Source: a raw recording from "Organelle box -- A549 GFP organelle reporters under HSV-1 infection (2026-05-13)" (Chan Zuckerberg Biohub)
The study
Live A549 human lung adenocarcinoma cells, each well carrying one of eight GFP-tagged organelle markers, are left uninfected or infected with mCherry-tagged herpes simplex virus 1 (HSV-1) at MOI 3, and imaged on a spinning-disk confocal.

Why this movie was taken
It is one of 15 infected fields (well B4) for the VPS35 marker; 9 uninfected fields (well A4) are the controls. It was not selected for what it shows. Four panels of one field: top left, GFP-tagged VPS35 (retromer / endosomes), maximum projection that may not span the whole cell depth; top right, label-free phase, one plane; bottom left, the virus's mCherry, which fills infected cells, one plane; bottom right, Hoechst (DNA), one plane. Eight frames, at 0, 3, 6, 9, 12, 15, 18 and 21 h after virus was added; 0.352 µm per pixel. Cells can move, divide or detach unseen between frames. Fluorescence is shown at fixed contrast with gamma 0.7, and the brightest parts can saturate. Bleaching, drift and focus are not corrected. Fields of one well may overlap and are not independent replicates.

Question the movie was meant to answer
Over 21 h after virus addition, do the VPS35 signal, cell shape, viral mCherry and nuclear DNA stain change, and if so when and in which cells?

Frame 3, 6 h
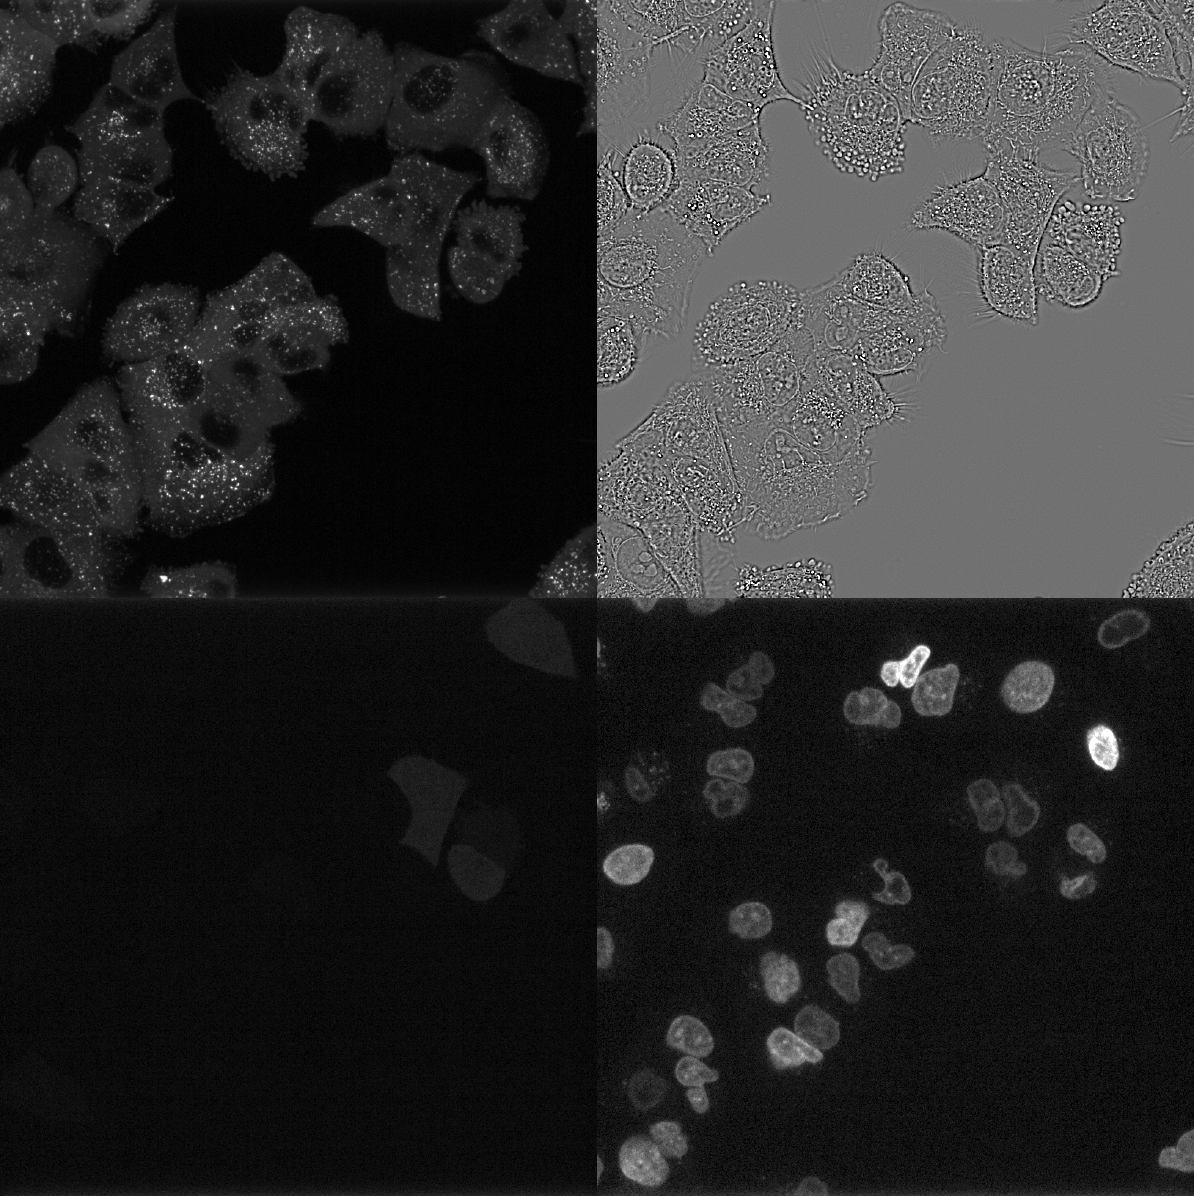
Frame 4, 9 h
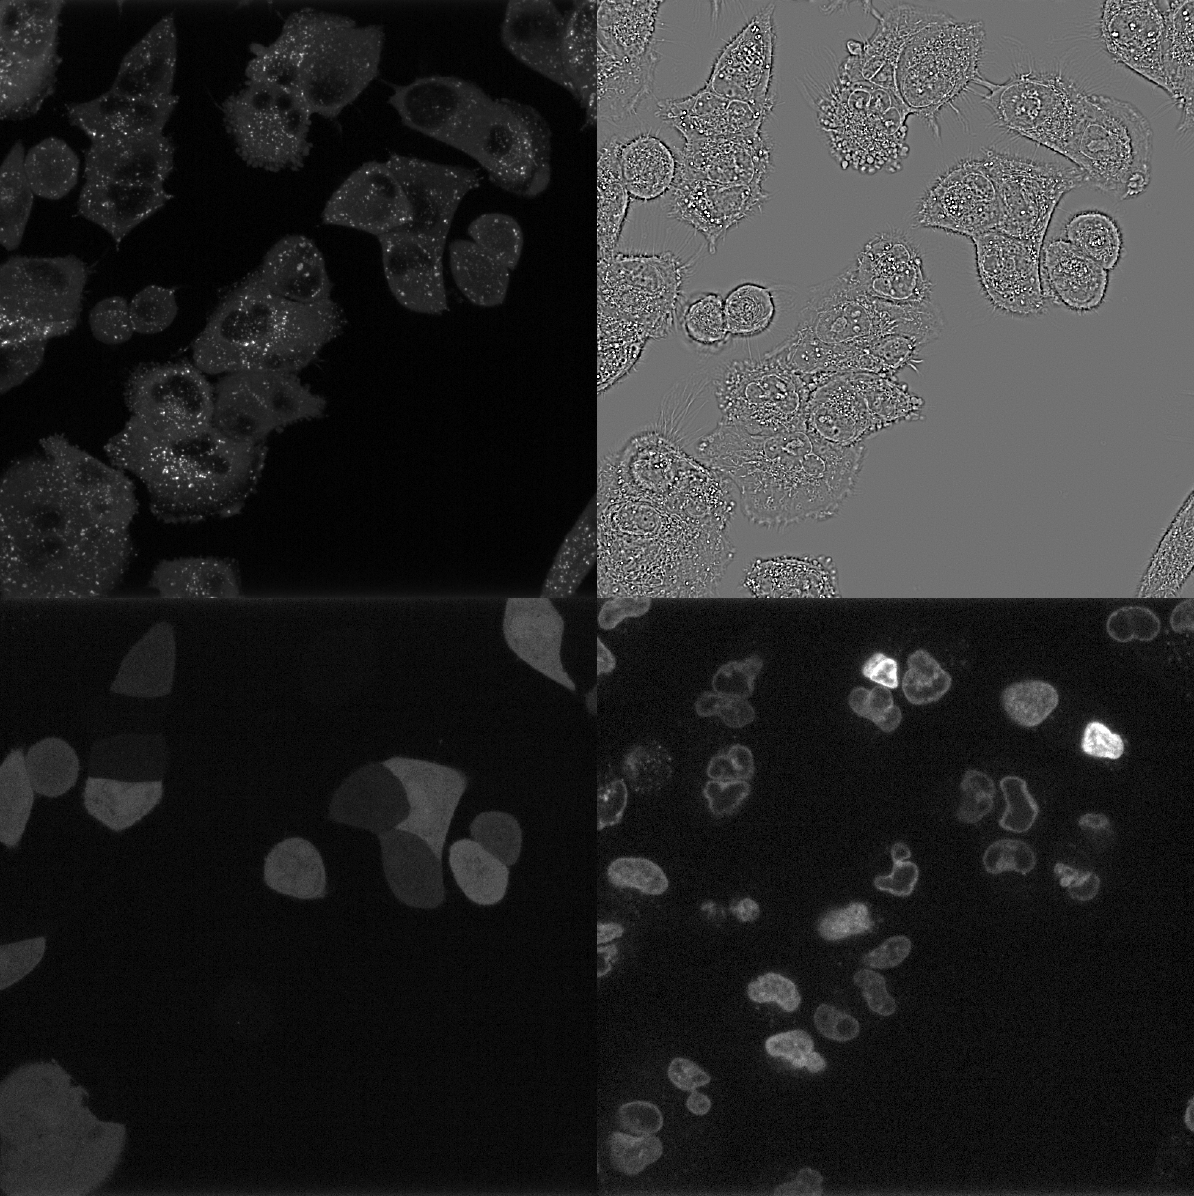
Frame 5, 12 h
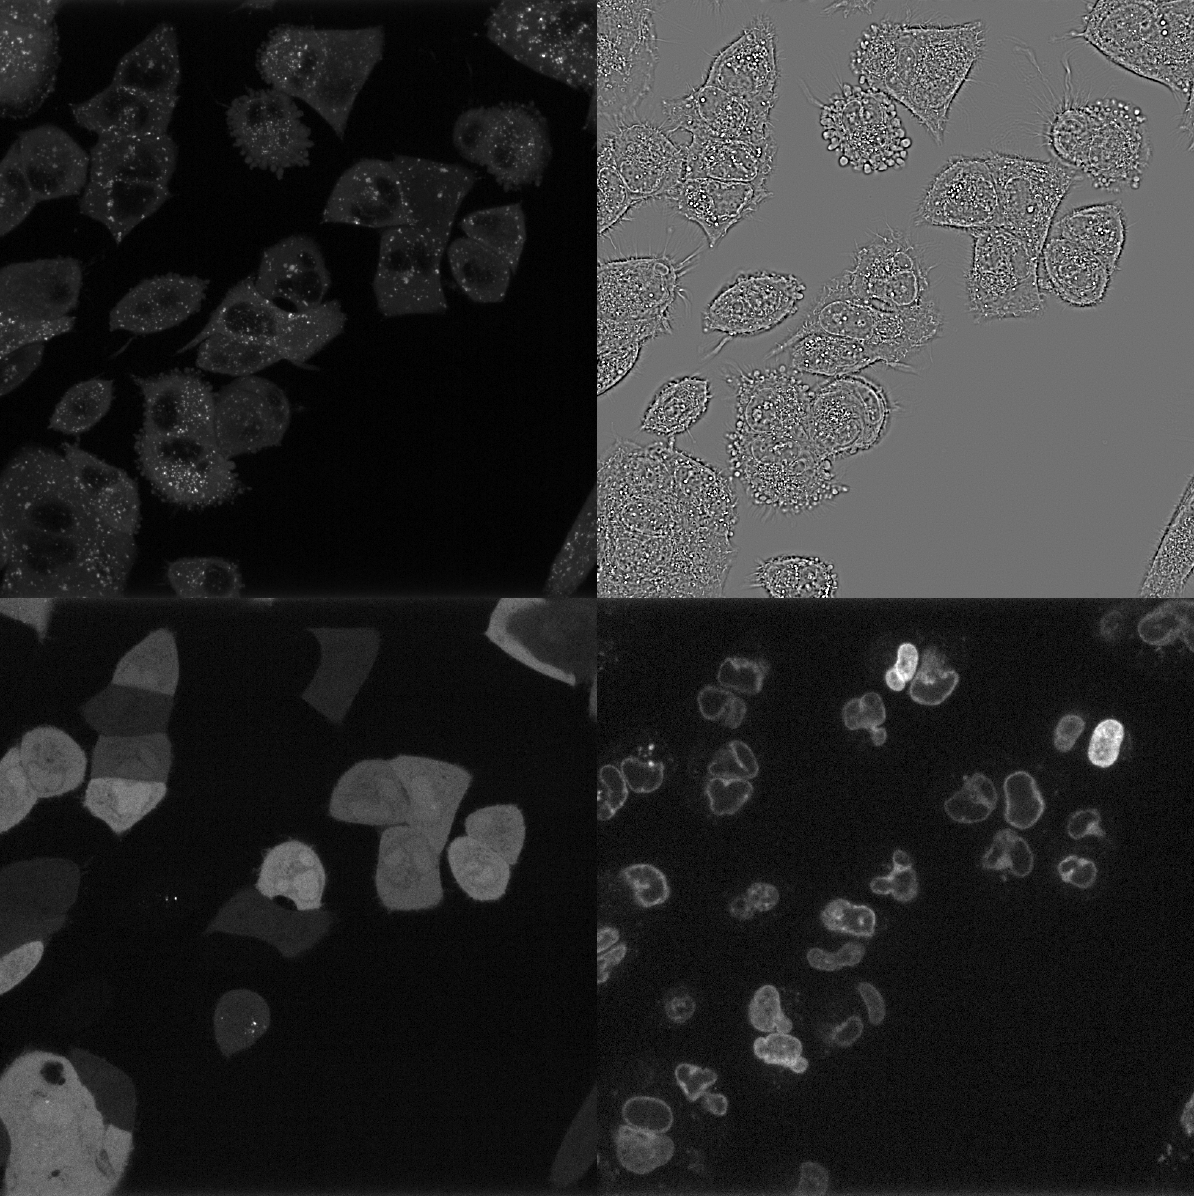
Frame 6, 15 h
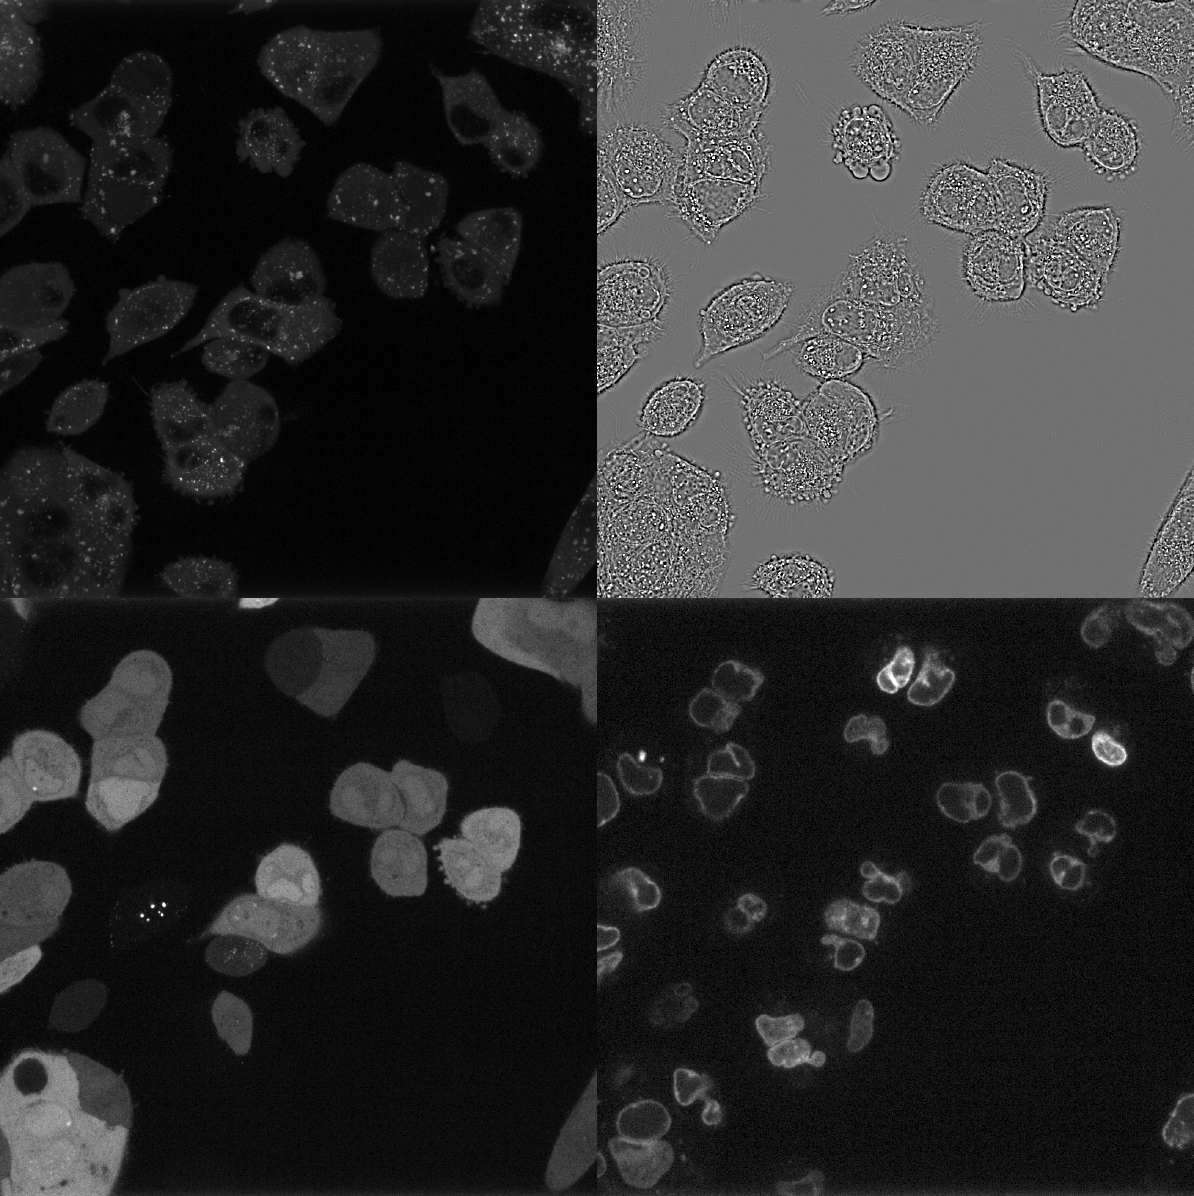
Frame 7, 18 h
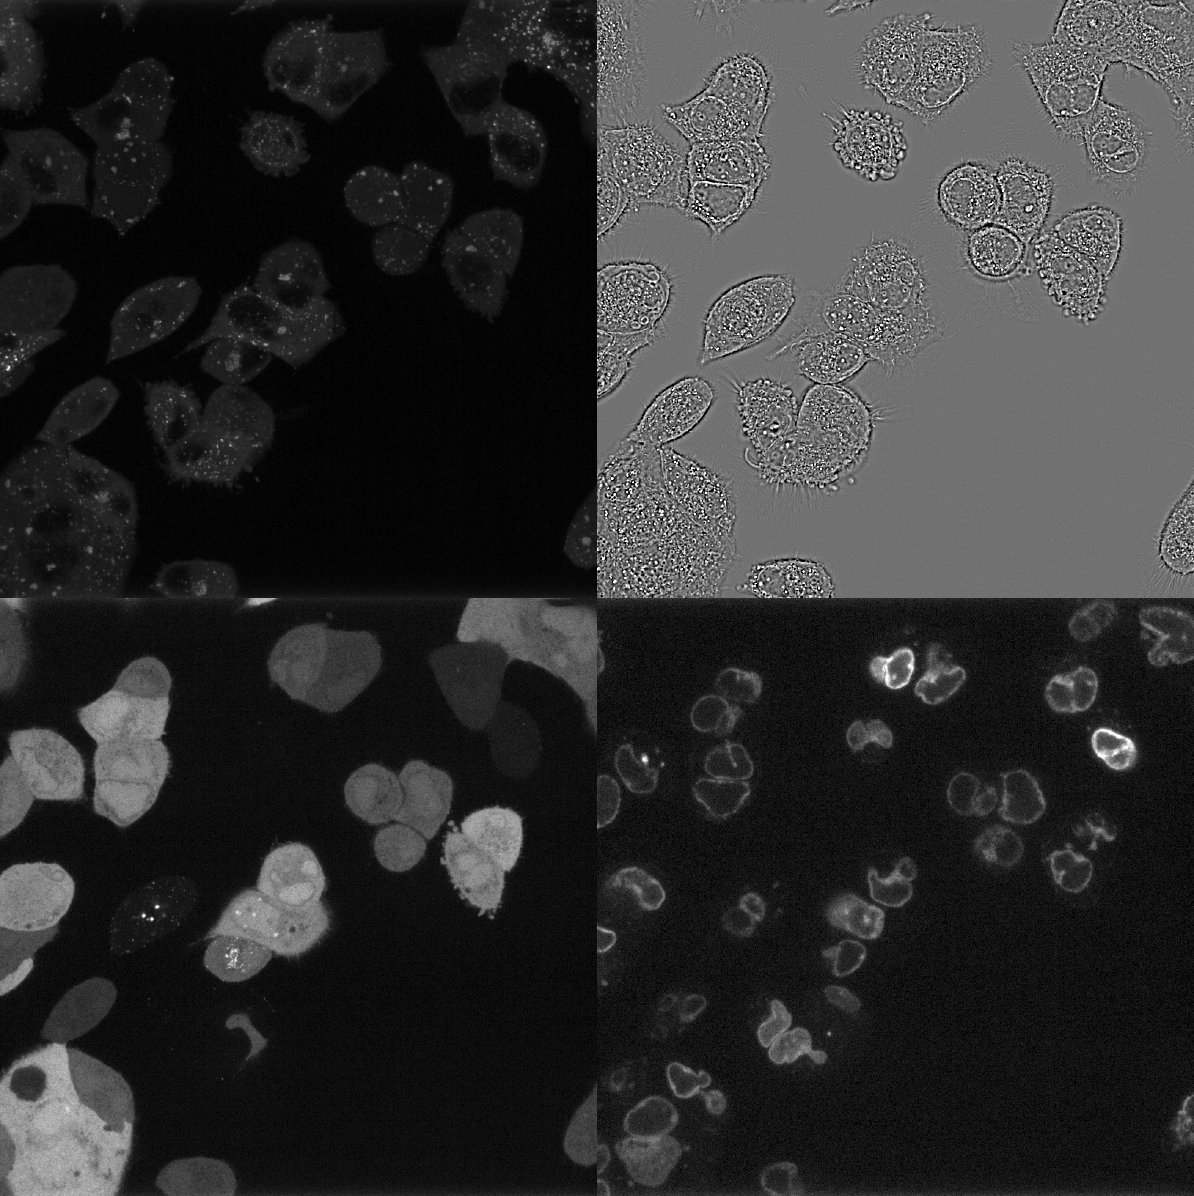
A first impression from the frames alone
Early reporter onset does not predict final level: early cells plateau and late starters overtake. Seen: the right-hand trio contains one of the first positive cells at 6 h, yet its mCherry stops rising around 12 h and stays moderate to 21 h. The second cell of the upper-left column is dim at 12 h and among the brightest by 18 to 21 h. The later starter of the upper pair passes its partner by 18 h, and the left-edge cell goes from dim at 12 h to very bright. Inference: onset time and expression capacity may be set by different things, such as viral dose versus cell state, or early cells may reach shutdown sooner. Rounding and a single optical plane can alter apparent brightness.

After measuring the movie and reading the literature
Early viral glow only weakly predicts final glow
In herpes-infected lung cells, when a cell first lights up with the viral reporter says little about how bright it ends: of 57 cells followed by hand, 4 of 16 early cells finished below the median and 8 of 21 late cells above it, with early cells on average somewhat brighter.

First, what could not be tested: mCherry is one plane, so total reporter per cell is unknown; sampling is 3-hourly; all infected fields are from one well; neither viral dose nor cell state was measured.

Infected A549 cells fill with viral mCherry. The first reader saw early cells stall and late cells overtake, and inferred that onset does not predict final level. The examples are real. The early trio cell rises from 34 at 6 h to 230 at 15 h and stays flat, while the second column cell goes from 47 at 12 h to 618, the left-edge cell from 36 to 547, and the later of the upper pair ends at 284 against 102. Noise is below 1 unit and uninfected fields stay dark. Two details were off: 1 of 3 trio cells is an early starter, and by whole-cell level its plateau is complete nearer 15 h.

The rule came from chosen cells. Another equally early cell reaches 468, and the latest starters end at 62-79. Among 57 hand-tracked cells in four fields, 4 of 16 early cells finish below the median and 8 of 21 late cells above it; onset against final level gives rho -0.35, p=0.007, and the later cell is brighter in 330 of 992 pairs. Automatic nuclear tracks agree (rho -0.34, n=67). No field is significant alone by hand, and stricter filters on the automatic tracks reduce the link to -0.24 (p=0.10, n=49) and -0.11 (n=27). So early cells tend to end brighter, weakly at best, and overtaking is common but a minority outcome.

Part of the trend is elapsed time: at equal age after onset, onset has no significant relation to level, and older infections are those that have levelled (6 of 9 earliest cells, none of 16 starting after 12 h). This argues against early cells generally ending lower through sooner shutdown. Single-plane imaging and rounding could change apparent levels, and the trio plateau is a plateau of in-plane concentration only, but they hardly explain a 13-fold rise. The mechanism is untested.

The trio's levels converge and nearest neighbours are slightly alike (p=0.038), but the test was post hoc and touching pairs in the same field diverge.

The dataset has no paper. The point is in print: PMC5671993 says of single HSV-1-infected cells that onset is not always indicative of expression level although the two correlate; PMC5676043 measures lag, slope and total separately. What remains new is only the cell line and longer time course.

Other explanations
1. Early cells reach shutdown sooner and so end lower, as a general rule. For: T1, and older infections level off. Against: onset <=7.5 h has the highest 21 h median, 495 (n=9), and 12 of 16 early hand-tracked cells are not below the median. About 8%; still possible for T1 itself.

2. Single plane, rounding or focus. For: trio outline area shrinks by a third and its true total cannot be measured, so the trio plateau is a plateau of concentration in one plane. Against: nuclear and whole-cell readings agree, and neighbours in the same plane rise several-fold. It could alter levels by an unknown amount, but hardly C2's 13-fold rise. About 10% as the main cause.

3. Bleaching or saturation. Against: other cells in the same frames keep rising; no automatically tracked cell exceeds 950 of 1000. About 3%.

4. Coupling of touching cells (fusion or shared local conditions). For: trio converges from 144/29/49 at 9 h to 177/135/154 at 12 h; nearest-neighbour difference 0.70 versus 1.05 log2 expected, p=0.038, n=25. Against: post hoc; nearest-neighbour onset similarity not significant (p=0.108); outlines and nuclei stay separate; U1/U2 and C1/C2 touch and diverge sharply. About 5%.

5. Tracking error. Real for some automatic tracks: track 6 in the main field passes from C3 to C4 and was kept by the default filter. Hand tracks give the same rho (-0.35) and the named main-field cells were checked in phase and Hoechst. It does not explain the overtaking.

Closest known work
NEAREST: PMC5671993 (opened in passages). HSV-1 mCherry-NLS recombinants, single-cell time-lapse: 'While the onset of expression is not always indicative of the levels of expression, there is a correlation between the two parameters (Supplementary Figure 3)'. Same conclusion. Differs: Vero cells, finer sampling, nuclear reporter under CMV promoter. Its supplementary figure was not seen. Left as new: only A549 cells and a longer, coarser time course.

PMC5676043 (opened in passages): HSV-1 CFP in H1299 cells; lag, slope and total measured per cell over 12 h, CV 0.34, 0.74, 0.88; mitosis lowers slope and total.

PMC10901367 (opened in passages): dual-reporter HSV-1 in single neurons and Vero cells; first reporter's timing weakly correlates with the second's (R2 0.23, 0.22), and dose shifts onset. Onset against onset, not level.

PMC4713429 (opened in passages): VSV single-cell delay, rate, rise and maximum; different virus.

Not opened: PMC8100109 (poliovirus kinetics); Cohen and Kobiler 2016, PMC5161387 (expression correlates with number of genomes; seen as a reference).

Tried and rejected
- Per-cell watershed areas: unreliable when touching cells are equally bright; individual integrated totals not used.
- Thresholded components for trio and pair: merged with neighbours at most times, used only for the trio mean at 15 h.
- Volume-integrated traces: impossible, one plane.
- Predictors of final level: nuclear area at 6 h rho -0.26 (p=0.033, uncorrected); GFP at 6 h -0.06; not pursued.
- Phase cross-correlation: implausible early shifts, not used.
- Stricter filters on automatic tracks weakened the onset-level link to non-significance; this is reported as evidence against, though those subsets are small.
- Hand tracks in other fields used easily seen cells, so choice is not random; field 13 cell a falls to 53-60 at 18-21 h, probably because the disc partly misses a shrunken cell. It was kept, and it works against the early-is-brighter link.

